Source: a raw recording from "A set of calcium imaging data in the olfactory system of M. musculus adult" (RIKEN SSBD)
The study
In vivo two-photon GCaMP imaging of the adult mouse olfactory system (sensory neuron cell bodies, their axon terminals in glomeruli, mitral/tufted cells), comparing activity during nasal airflow (natural breathing, artificial sniffing or continuous flow) and during odors at several dilutions.

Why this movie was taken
It is the continuous-airflow recording for benzaldehyde 1:10000; a companion uses periodic airflow, one artificial sniff per 0.6 s. Odor, dilution and airflow are inferred from file labels; the odor itself may be pulsed. The signal is from mitral/tufted cells, inferred to be dendrites in glomeruli; the GCaMP variant is not recorded. Both panels show the same 509 x 24 µm strip (0.66 µm per pixel, enlarged 3x). Top: gray fluorescence, fixed contrast, lightly smoothed. Bottom: dF/F against the 41-46 s mean, 4 µm blur: black no change, red +30%, yellow +80%, white +150% or more, blue -25%, cyan -50%. The 188 frames are 0.106 s apart, each the mean of 3 scans, covering 41.0-60.8 s of a 315 s recording. Stimulus times are not recorded; the first of six presentations is inferred at about 48 s. Detector offset, motion and bleaching are uncorrected.

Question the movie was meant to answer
Does mitral/tufted fluorescence change around odor presentation under continuous airflow and, if so, where, when and with what time course?

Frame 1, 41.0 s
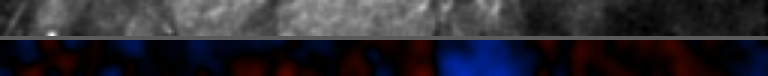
The strip crosses the glomerular layer of the olfactory bulb, where mitral and tufted cells send apical dendritic tufts into glomeruli. Each glomerulus collects the axons of sensory neurons that express one odorant receptor, so the tufts sharing it tend to receive the same input. Sensory axons release glutamate onto the tufts, directly and through external tufted cells, while periglomerular and short-axon cells inhibit them (PMC6565375). GCaMP reports the calcium that enters during spiking and synaptic drive, and it lags and smooths the electrical activity. Normally each inhalation delivers odor and also presses on mechanosensitive sensory neurons, pacing the projection neurons glomerulus by glomerulus (PMC12506969). Steady airflow removes that rhythm, so the experiment asks what dilute benzaldehyde does to the tufts without it.

The tufts now appear to be at rest, about 7 s before the inferred odor. Resting GCaMP fills broad patches of neuropil split by darker gaps, probably glomeruli and their borders, and one end of the strip is dim. Most tufts sit within a few percent of their 41-46 s mean, with weak, patchy deviations that could be noise. One domain about 60 µm wide, roughly glomerulus-sized, lies about 11% below its mean. Its tufts probably fluctuate spontaneously and are caught in a low phase; inhibition or tissue motion could also lower the signal.

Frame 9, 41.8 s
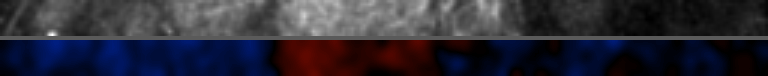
Tufts of individual glomeruli are fluctuating on their own before any odor is expected. In the large central domain, about 100 µm across, calcium is about 8% below its mean at 41.5 s, crosses it within 0.2 s and is 7-8% above it at 41.7-41.8 s. The change fills the domain and stops at its dark borders while the tissue texture holds still, so a shared synaptic burst fits better than tissue motion. Elsewhere, external tufted cells burst spontaneously (PMC5776129), although in slices they make no detectable chemical synapses on one another (PMC8664379), so common input may matter as much as local coupling. Sensory axons are a likely source here: in the companion recording this same domain rises and falls by about 25% with every artificial sniff before odor, so its tufts readily follow airflow, and residual fluctuation in the steady flow could drive them.

The domain that began low is back near its mean by 41.2 s, passes briefly above it at 41.5 s, then settles, which supports a spontaneous low phase over a lasting inhibition. Tufts on the dim-free side of the central domain fall mildly below their means as it rises. Lateral inhibition could link the two, but a similar dip at 41.3 s came without any such burst.

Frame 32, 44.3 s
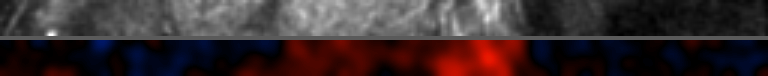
Glomeruli are still active without odor, each rising and falling within a second or so. The largest swing is in the roughly 60 µm domain beside the dim end: its tufts rise about 11% at 42.7 s, fall about 8% below their mean by 43.4 s, then climb to about +20% at 44.3 s. The rise fills the domain and stops at its border with the dim tissue, as expected if a burst or a shared sensory input engages the tufts of one glomerulus. The fine processes there brighten with it and do not move sideways, which suits calcium entering active dendrites.

The partnerships change from moment to moment. Most bright domains rise together at 42.7 s, the central domain and this neighbor dip together at 43.4 s, and at 43.9 s a domain on the other side rises while this one stays low. That weakens the earlier suggestion of lateral inhibition as a fixed link. Mostly local activity, with input occasionally shared between glomeruli, fits better. An odor response must therefore outlast or exceed these swings of roughly 10-20%.

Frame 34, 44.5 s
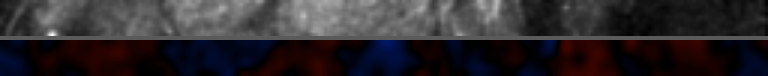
The tufts in the domain beside the dim end do not hold their rise, so the burst was brief. Their calcium falls from about +20% to +6% within one 0.1 s frame and reaches the mean by 44.5 s. The central domain drops in the same step, from about +8% to slightly below its mean.

The fall is quick, but this indicator can follow it: in the companion recording the central tufts can lose about 25% in one frame at the end of an artificial sniff. The tissue does not shift sideways, and the fine processes keep their pattern as they dim, so a focus change is not needed, although a small axial movement cannot be excluded. External tufted bursts last a fraction of a second, and inhibition from periglomerular cells could end one this sharply; probably that is what happens here.

The remaining weak rises and dips are patchy and near the noise, especially in the dim tissue. Speed alone will therefore not separate odor from spontaneous activity; an odor response should stand out by size, duration and the set of glomeruli it recruits.

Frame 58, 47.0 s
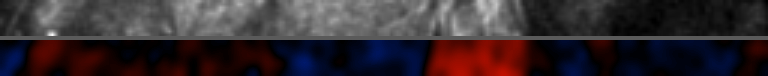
Neighboring glomeruli now take separate turns being active, still about 1 s before the inferred odor. The central tufts do not hold a plateau but rise again and again, to about +14% at 45.4 s and +8-9% at 45.8, 46.2 and 46.6-46.7 s, with dips as deep as -8% between, and are about 5% below their mean at 47.0 s. Tufts beside the dim end are about 10% low at 45.2-45.3 s, raised to about +12% at 45.9-46.2 s and slightly low again at 46.6-46.7 s, then reach about +17% across the whole domain at 47.0 s.

At 45.3 and 47.0 s the two domains have opposite signs on either side of one narrow dark border, which a shared focus shift does not easily explain. The central rises, roughly 0.3-0.5 s apart, suggest repeated short bursts of external tufted cells or repeated small inputs from sensory axons. Lateral inhibition could create the alternation, but both domains rose together at 46.2 s, so loosely coupled local bursts fit better. The latest rise does not exceed the one at 44.3 s, so it is not yet evidence of odor.

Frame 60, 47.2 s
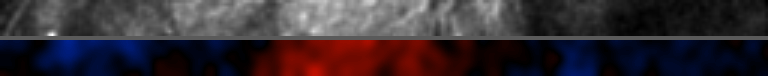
The central glomerulus is taking over as its neighbor beside the dim end falls quiet. The neighbor's tufts drop from about +17% to +11% at 47.1 s and are near their mean at 47.2 s. Over the same 0.2 s the central tufts go from about 4% below their mean to +14%, matching their strongest rise so far, while the glomeruli at the end opposite the dim tissue dip by about 5%.

The central rise is fast enough for a shared burst of external tufted and mitral/tufted cells, which would load the whole tuft with calcium. The neighbor's fall, about 14% in 0.2 s, is within what this indicator can follow, and neither domain moves sideways or loses its fine pattern. Two glomeruli finishing and starting their own bursts is therefore the simplest reading. Lateral inhibition of one by the other is possible but not shown, since earlier the two have also risen together.

Odor is inferred at about 48 s with no recorded time, so an early response is possible. A central rise that persists, or that recruits other glomeruli, would be needed to suggest odor.

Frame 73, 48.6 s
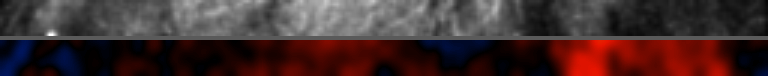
Tufts in the dim tissue, quiet until now, have suddenly become active, the first plausible sign of an odor response. They are still slightly below their mean at 48.5 s. By 48.6 s they reach about +15-25% across some 115 µm, and raw fluorescence rises too. The rise is strongest in a patch about 35 µm wide, so it probably spans more than one glomerulus. If benzaldehyde is arriving, sensory axons there would be releasing glutamate and driving calcium into the tufts. The timing fits the inferred 48 s onset, but one frame cannot exclude a spontaneous burst or focus shift. The adjoining brighter domain stays at its mean, which argues against a uniform shift and shows that the dim tissue's lead does not come only from its low resting signal.

The central tufts fade over about half a second after 47.2 s, supporting real calcium there. They dip about 9% below their mean at 48.3 s, then rise about 8% at 48.6 s. The domain on their far side rises at 48.4 s and largely falls back, so ongoing fluctuations continue alongside any odor response.

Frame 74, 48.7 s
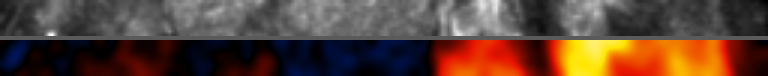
Several glomeruli are now strongly recruited, most likely by benzaldehyde. Tufts in the dim tissue climb from about +25% to about +85% in the patch that led at 48.6 s. A second patch toward the far end rises to around +55%, with slightly weaker signal between them, so at least two glomeruli probably lie there. This clearly exceeds the earlier spontaneous swings, none above about 20%, and continues the rise, making a real calcium response much more likely.

Tufts in the brighter adjoining domain, at their mean one frame ago, now rise to about +35%, and their raw fluorescence brightens. That glomerulus was not unresponsive at 48.6 s but about 0.1 s later, perhaps because its receptor is less sensitive or its tufts reach threshold later. The dark border between the two groups barely changes, as expected if each glomerulus has its own axon input.

Central tufts fall from about +8% to slightly below their mean. Lateral inhibition could contribute, but similar dips occurred before odor.

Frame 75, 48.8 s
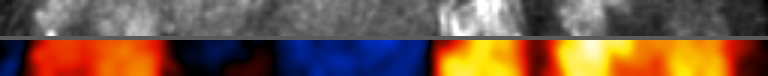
Benzaldehyde is probably recruiting glomeruli in sequence. Tufts toward the end opposite the dim tissue, near their mean 0.1 s ago, jump to about +40% across roughly 90 µm, and their raw fluorescence brightens. A slightly weaker line divides the stretch, so two glomeruli may lie there. They follow the dim-tissue tufts by about 0.2 s and the domain beside the dim end by about 0.1 s. Less sensitive receptors, whose axons take longer to drive the tufts to threshold, could explain that order, which the companion recording repeats with sniffed odor.

Tufts in the earlier glomeruli keep loading calcium: the domain beside the dim end about doubles to +75%, and the leading dim-tissue patch passes +100%, while the second patch there rises only slightly.

The central tufts instead sink to about -13% throughout their domain, deeper than any of their dips before odor, and the domain beyond them stays near its mean. That selectivity argues against a uniform focus shift. Lateral inhibition through short-axon cells, which link glomeruli, is now more plausible for the central dip, but it must persist to stand out from the earlier fluctuations.

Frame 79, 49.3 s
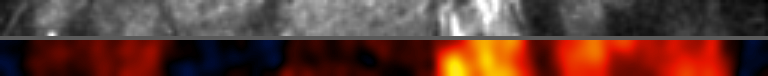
The first wave of the glomerular response has peaked and is fading in every recruited glomerulus, at a different pace in each. The leading dim-tissue patch peaks first, at about +108% at 48.8 s, and is down to +40% by 49.3 s. Tufts beside the dim end peak at about +100% at 48.9 s and still hold near +60%. The last tufts recruited, opposite the dim tissue, reach about +80% at 48.9 s, then fall steadily to roughly +10-15%, the most complete loss.

So brief a peak, shared by all three groups, suggests synchronous drive cut short by inhibition or by falling axon input. Each glomerulus also keeps its own share, so local differences in receptor sensitivity or periglomerular inhibition probably shape how much is lost. Whether benzaldehyde is still flowing is unknown.

Central tufts stay about 9-13% below their mean through 49.1 s, then rise to about +5% by 49.2 s. A dip spanning their neighbors' peak supports lateral inhibition that lifts as they quiet. The tissue moves sideways by no more than about a micrometer and the far-side domain stays near its mean, so a field-wide shift is an unlikely cause.

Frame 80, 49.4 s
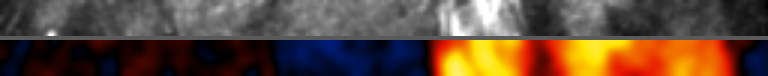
Benzaldehyde-responsive glomeruli are being driven a second time. Tufts in the dim tissue rebound from about +40% to about +75% in the leading patch and +53% in the second, and those in the domain beside the dim end rise from about +58% to +77%. A renewed pulse of axon input or a second tuft burst could load calcium this quickly. The order repeats the onset, with the dim tissue again rising most steeply.

Central tufts fall from about +5% to 6% below their mean in the same step, so their recovery was not a lasting release from inhibition. Their turn downward just as the neighbors rise fits inhibition that follows the neighbors' activity, since short-axon cells carry it from one glomerulus to others. The dip is still small, however, and no larger than the spontaneous ones.

Tufts in the last-recruited glomeruli have not joined the second wave and drop to near their mean. They also lagged at the onset, so whether their input has ended or is merely late cannot yet be told.

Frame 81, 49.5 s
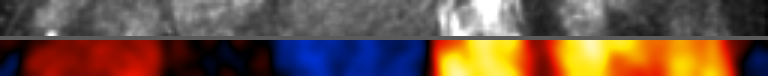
The glomeruli opposite the dim tissue have been recruited again, so odor drive to them has probably not ended. Their tufts rise from near their mean to about +20% across the same 90 µm or so as at 48.8 s, one frame behind the others as before, and their raw fluorescence brightens. Tufts beside the dim end and in the leading dim-tissue patch climb further, to around +90%. All three groups thus come in two waves, about 0.6 s apart.

External tufted cells under steady axon drive could burst, be inhibited and burst again. Pulsed odor delivery or residual breathing could also set such a rhythm. In the companion recording these glomeruli also rise twice, about 0.5-0.6 s apart, and there the two waves fall on successive sniffs, so odor reaching the nose in two pulses is a real possibility here.

The central tufts sink to about -14%, repeating the opposition seen at 48.8 s. That repetition strengthens lateral inhibition through short-axon cells. In the companion recording the same domain falls much further during odor, while the domain on its far side keeps its airflow rhythm, which also favors selective inhibition over loss of flow.

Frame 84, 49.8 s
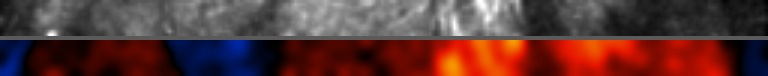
The benzaldehyde-responsive glomeruli have passed a second, smaller peak and are falling together. Tufts opposite the dim tissue reach about +40% at 49.6 s, against about +80% in their first wave, then drop to roughly +5-10% by 49.8 s. Synaptic depression, receptor adaptation or stronger local inhibition could weaken the second wave; in the dim tissue and beside it the loss is only about 15%, so the cause acts glomerulus by glomerulus. Those tufts also decline over the last two frames, yet stay near +40% beside the dim end and +20-30% in the dim tissue, so their calcium outlasts the other group's.

The central tufts reach about -17% at 49.6 s, their lowest point so far, then climb to about +10% as the active glomeruli fade, as they did more weakly at 49.2 s. This repeat fits lateral inhibition that lifts as neighbors quiet. The domain on their far side dips about 8% as they recover, so the effect is not common to all unrecruited glomeruli; selective connections are expected, because strong lateral inhibition usually comes from only a few surrounding glomeruli (PMC6367436). The swings follow the neighbors' two waves, so whatever sets that rhythm paces the inhibition too.

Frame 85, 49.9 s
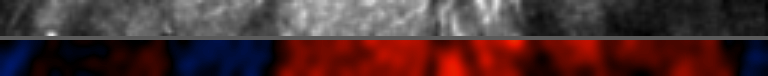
The central glomerulus is becoming active as the odor-responsive ones quiet. Its tufts climb from about +10% to +17% throughout the domain, while those beside the dim end fall from roughly +40% to +19% and the leading dim-tissue tufts drop from about +32% to +15%. For the moment, calcium is raised to a similar degree in all three.

Lifting lateral inhibition could return the central tufts to their mean, but going this far above it needs something more: a rebound burst by external tufted cells, or renewed airflow-driven or weak odor input from sensory axons. A central rise of nearly this size also came at 47.2 s, before odor was expected, so the overshoot by itself does not prove a rebound from odor-evoked inhibition. The domain on the far side stays about 5% below its mean, so whatever drives the central tufts is confined to their glomerulus.

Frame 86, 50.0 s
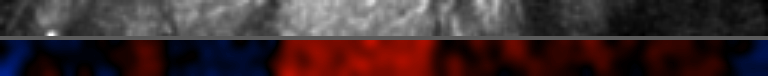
The odor-responsive glomeruli have nearly emptied of extra calcium, while the central one stays active. Tufts beside the dim end drop from about +19% to +5%, and the leading dim-tissue tufts from about +15% to +5%. The central tufts hold near +17%, right up to the border with their quiet neighbor.

Falling axon input or feedback inhibition from periglomerular cells probably ended the drive about 1.4 s after the first rise. The loss is steep, roughly halving or more in each 0.1 s frame, but three domains share this pace at the end of the response, and the processes beside the dim end dim without moving sideways, so fast calcium clearance is a sufficient explanation.

This pairing, central high and neighbor near its mean, matches 47.2 s, before odor was expected, so it carries no clear odor signature. What sets the response apart is the size and duration of the preceding rises. Peaks in the glomeruli opposite the dim tissue at 48.9 and 49.6 s predict another near 50.3 s if the rhythm and odor drive both persist.

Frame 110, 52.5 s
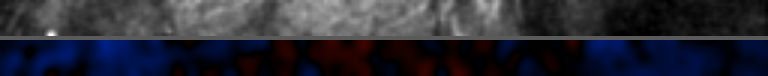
The benzaldehyde response is over, and the glomeruli are back to baseline activity or slightly below. Tufts in the leading dim-tissue patch fall about 9% below their mean by 50.4 s, stay 7-10% under it for most of the next second or so and remain a few percent low through 52.5 s, while those beside the dim end dip for about a second and return to near their mean, with one brief rise to +14% at 51.5 s. Lingering periglomerular inhibition or after-hyperpolarization of the tufted cells could produce such an undershoot; the companion recording shows one of similar size in the same tissue, which makes chance focus drift less likely, though bleaching could contribute. Tufts opposite the dim tissue show only weak, patchy rises of about 5% at 50.4-50.8 s, so the third wave I predicted near 50.3 s did not appear, probably because odor drive had ended.

The central tufts lose their rise by 50.4 s, sink about 5% below their mean, then return to about +15% at 51.7 s, filling their domain while both neighbors are low. No strong neighboring response precedes this rise, so release from odor-evoked lateral inhibition is not needed; spontaneous bursting or airflow-driven input fits better.

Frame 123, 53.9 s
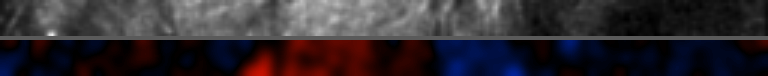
The glomeruli are back to small, separate fluctuations, with no renewed benzaldehyde response. Tufts opposite the dim tissue rise only to about +10% at 52.8 s, then fall back. The central tufts sink to about -12% throughout their domain at 53.0 s, recover in steps and reach about +10% by 53.7 s, staying raised at 53.9 s while those beside the dim end drop about 7% below their mean.

The central dip is nearly as deep as the one at 48.8 s, though shallower than at 49.6 s, yet now no neighbor is strongly active. A single dip therefore cannot be taken as odor-evoked lateral inhibition; its repetition in step with the neighbors during odor is the better evidence. Bright processes in the domain fade and return with the tufts' calcium, as expected if they are the active dendrites. A patch of the dark border beside this glomerulus brightens by roughly 15-20% for 0.2-0.3 s at 53.0 and 53.9 s, once as the central tufts dip and once as they are raised, so it probably has its own activity, perhaps that of a juxtaglomerular tufted cell. Spontaneous bursting may still underlie the later central rise.

Dim-tissue tufts fluctuate between their mean and about -8%, so their undershoot is shallow and uneven but has not fully lifted.

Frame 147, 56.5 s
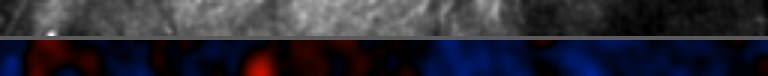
The central glomerulus goes through another spontaneous cycle while the benzaldehyde-responsive ones stay quiet. Its tufts stay about 2-5% below their mean from 54.3 to 54.9 s. They rise about 9% at 55.1-55.2 s together with the domain on their far side, then reach about +18% alone at 55.4 s and hold +16% at 55.6 s as that domain falls back. The central rise stops at both borders, then fades to about +5% by 56.0 s and near the mean by 56.5 s. A shared tuft burst, probably led by external tufted cells or by airflow-driven axons, fits this course.

Tufts beside the dim end stay about 5-12% low from 55.2 to 56.1 s, and dim-tissue tufts are mostly slightly low, so neither shows renewed odor drive.

The border patch has its largest transient, about +27% for some 0.3 s at 54.5-54.6 s, is near its mean as the central tufts peak and returns to about +20% at 56.5 s. It is about 17 µm wide, cut by the strip's edge, and follows neither adjoining glomerulus closely. A tufted-cell body or process at the glomerular border, firing on its own, is a likely source, though local focus changes cannot be excluded.

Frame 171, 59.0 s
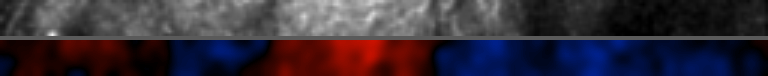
The glomeruli are still cycling spontaneously, with no sign of renewed benzaldehyde drive. Central tufts sink to about -12% throughout their domain at 57.2-57.3 s, swing between about +10% and -9% over the next second, then reach about +14% at 59.0 s. The domain on their far side falls about 6% below its mean in that last step while the one beyond it rises weakly, so activity again differs from glomerulus to glomerulus. A shared tuft burst or brief sensory input probably drives the central rise; the bright processes dim and brighten with the rest of the domain, as active dendrites would. The border patch, about +20% at 56.6 s, is only weakly raised during the 57.3 s dip, so the two do not depend on each other.

Tufts beside the dim end are often about 8-13% low but recover to about +5% at 57.1 and 58.3-58.5 s, and the dim-tissue tufts are mostly 3-10% low. Repeated recovery argues against steady focus drift or lasting odor-evoked inhibition in the first domain; spontaneous input that comes and goes fits better. Uniform bleaching alone would not spare the other glomeruli.

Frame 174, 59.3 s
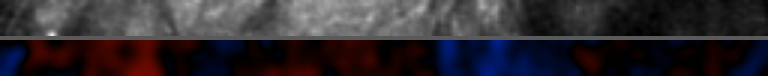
The central glomerulus is ending another brief spontaneous burst, and activity passes weakly to other glomeruli without any odor-like recruitment. Central tufts fall from about +14% to +6% by 59.1 s, pick up slightly to +9% at 59.2 s and are only about 3% above their mean at 59.3 s. The first step, about 8% in 0.1 s, is no faster than other falls in these glomeruli, so the end of a short burst explains it. The domain on their far side recovers from 6% below its mean in that same step, passes to about +6% and settles again, another small, separate fluctuation.

Tufts opposite the dim tissue reach only about +8% at 59.3 s, on one side of their stretch, far short of their +80% odor peak, which fits local bursting.

Dim-tissue tufts climb from about 10% low to their mean by 59.2 s, while those beside the dim end stay about 7-11% low. The two odor-responsive groups therefore do not share one lasting suppression. Weaker spontaneous input is likelier for the low domain than lingering odor-evoked inhibition.

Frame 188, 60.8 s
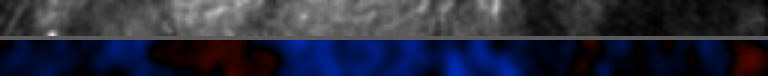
The glomeruli end the recording in unsynchronized, low-level activity, with no second benzaldehyde response. Central tufts rise again to about +7% at 59.5 s, fall below their mean by 59.8 s and reach about 10-12% below it at 60.7-60.8 s. Tufts opposite the dim tissue are raised about 7% at 60.2 s, and those on the central domain's far side about 4% at 60.8 s, as expected of loosely coupled local bursts.

Tufts beside the dim end return to their mean at 59.5 s and slightly above it at 60.5 s, but are about 10-14% low for most of the time between and again at the end. Their low state is therefore intermittent, and fluctuating input fits it best. The border patch brightens by about 15-20% at 60.4 s while the central tufts are near their mean, again on its own schedule, which suits a separate cell or process.

Only the 48.6-50.0 s response, reaching about +80-110% in several glomeruli, clearly exceeds this background of at most about 20%. One presentation without a recorded stimulus time makes odor its probable, not proven, cause.

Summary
Sensory axons that express one receptor converge on a glomerulus and drive the mitral/tufted dendrites there, while periglomerular and short-axon cells inhibit them. GCaMP reports the resulting tuft calcium. From 41 to 48.5 s, under airflow meant to be continuous, single glomeruli rose and fell by about 10-20%, including the central one at 47.2 s, mostly independently of one another. The tissue shifted sideways by no more than about a micrometer and each domain's fine texture followed its own signal, so local bursting or small airflow-driven inputs fit better than focus shifts, although axial motion was not measured.

At 48.6 s tufts in the dim tissue rose, followed by the domain beside it at 48.7 s and those at the opposite end at 48.8 s. Peaks averaged about 70-110%. All three groups came in two waves, near 48.9 and 49.5-49.6 s: the opposite end fell almost to its mean between them, while the others kept about +40-60%. The central glomerulus dipped with each wave, to -13% and -17%, then rose to +17% at 49.9-50.0 s. By 50.0-50.4 s the response was over, leaving the dim tissue a few percent, at most 10%, below its mean. Small, unsynchronized fluctuations continued to 60.8 s.

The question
The movie answers this partly. Mitral/tufted fluorescence does change near the inferred 48 s odor onset: it starts at 48.6 s, peaks at 48.8-49.0 s and again at 49.5-49.6 s, and ends by about 50.0-50.4 s. At 49.4 s, tufts beside and within the dim tissue are strongly raised, the central domain is slightly low and the opposite end is near its mean, although that end rises at 48.8-49.0 and 49.5-49.6 s. Frames at 41.0, 47.2, 52.5 and 60.8 s show the weaker background. Time course is clear to about 0.1 s, but finer shape is blurred by GCaMP kinetics. The companion, one sniff per 0.6 s, recruits the same glomeruli in the same order from about 49.1 s, also in two waves, which supports odor as the cause. Without a recorded stimulus time, further repeats or an odor-free control, it is still probable rather than proven.

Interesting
1. Glomeruli joined in order, over about 0.15-0.2 s, here and in the companion. Receptor sensitivity or tuft threshold could set this. I am fairly sure of the order: at 48.6 s the domain beside the dim tissue had not moved at all, so low resting signal does not explain it. Test whether it repeats over all six presentations, and whether delays shorten at higher concentration.

2. The response came in two waves, about 0.5-0.6 s apart, while central tufts dipped. Pulsed odor, a circuit rhythm or residual breathing could pace them. Inhibition of the central tufts is moderately likely: a dip to -12% at 53.0 s came without active neighbors, but in the companion the same domain averages about -28% during odor, against no less than about -7% over equal spans elsewhere, while the domain next to it keeps its airflow rhythm. Record odor at the nose and respiration, then block GABA receptors locally.

3. The central tufts are the airflow followers. They swing about ±25% with every sniff in the companion but lose that rhythm here, leaving irregular rises of about 8-18%, with peaks near 50.0, 51.7, 53.8, 55.4 and 59.0 s. Their spacing of roughly 2 s is not distinguishable from slow noise in this short record. Compute the full trace's spectrum, stop the airflow, and block glutamate receptors to separate residual mechanosensory drive from external tufted bursting.

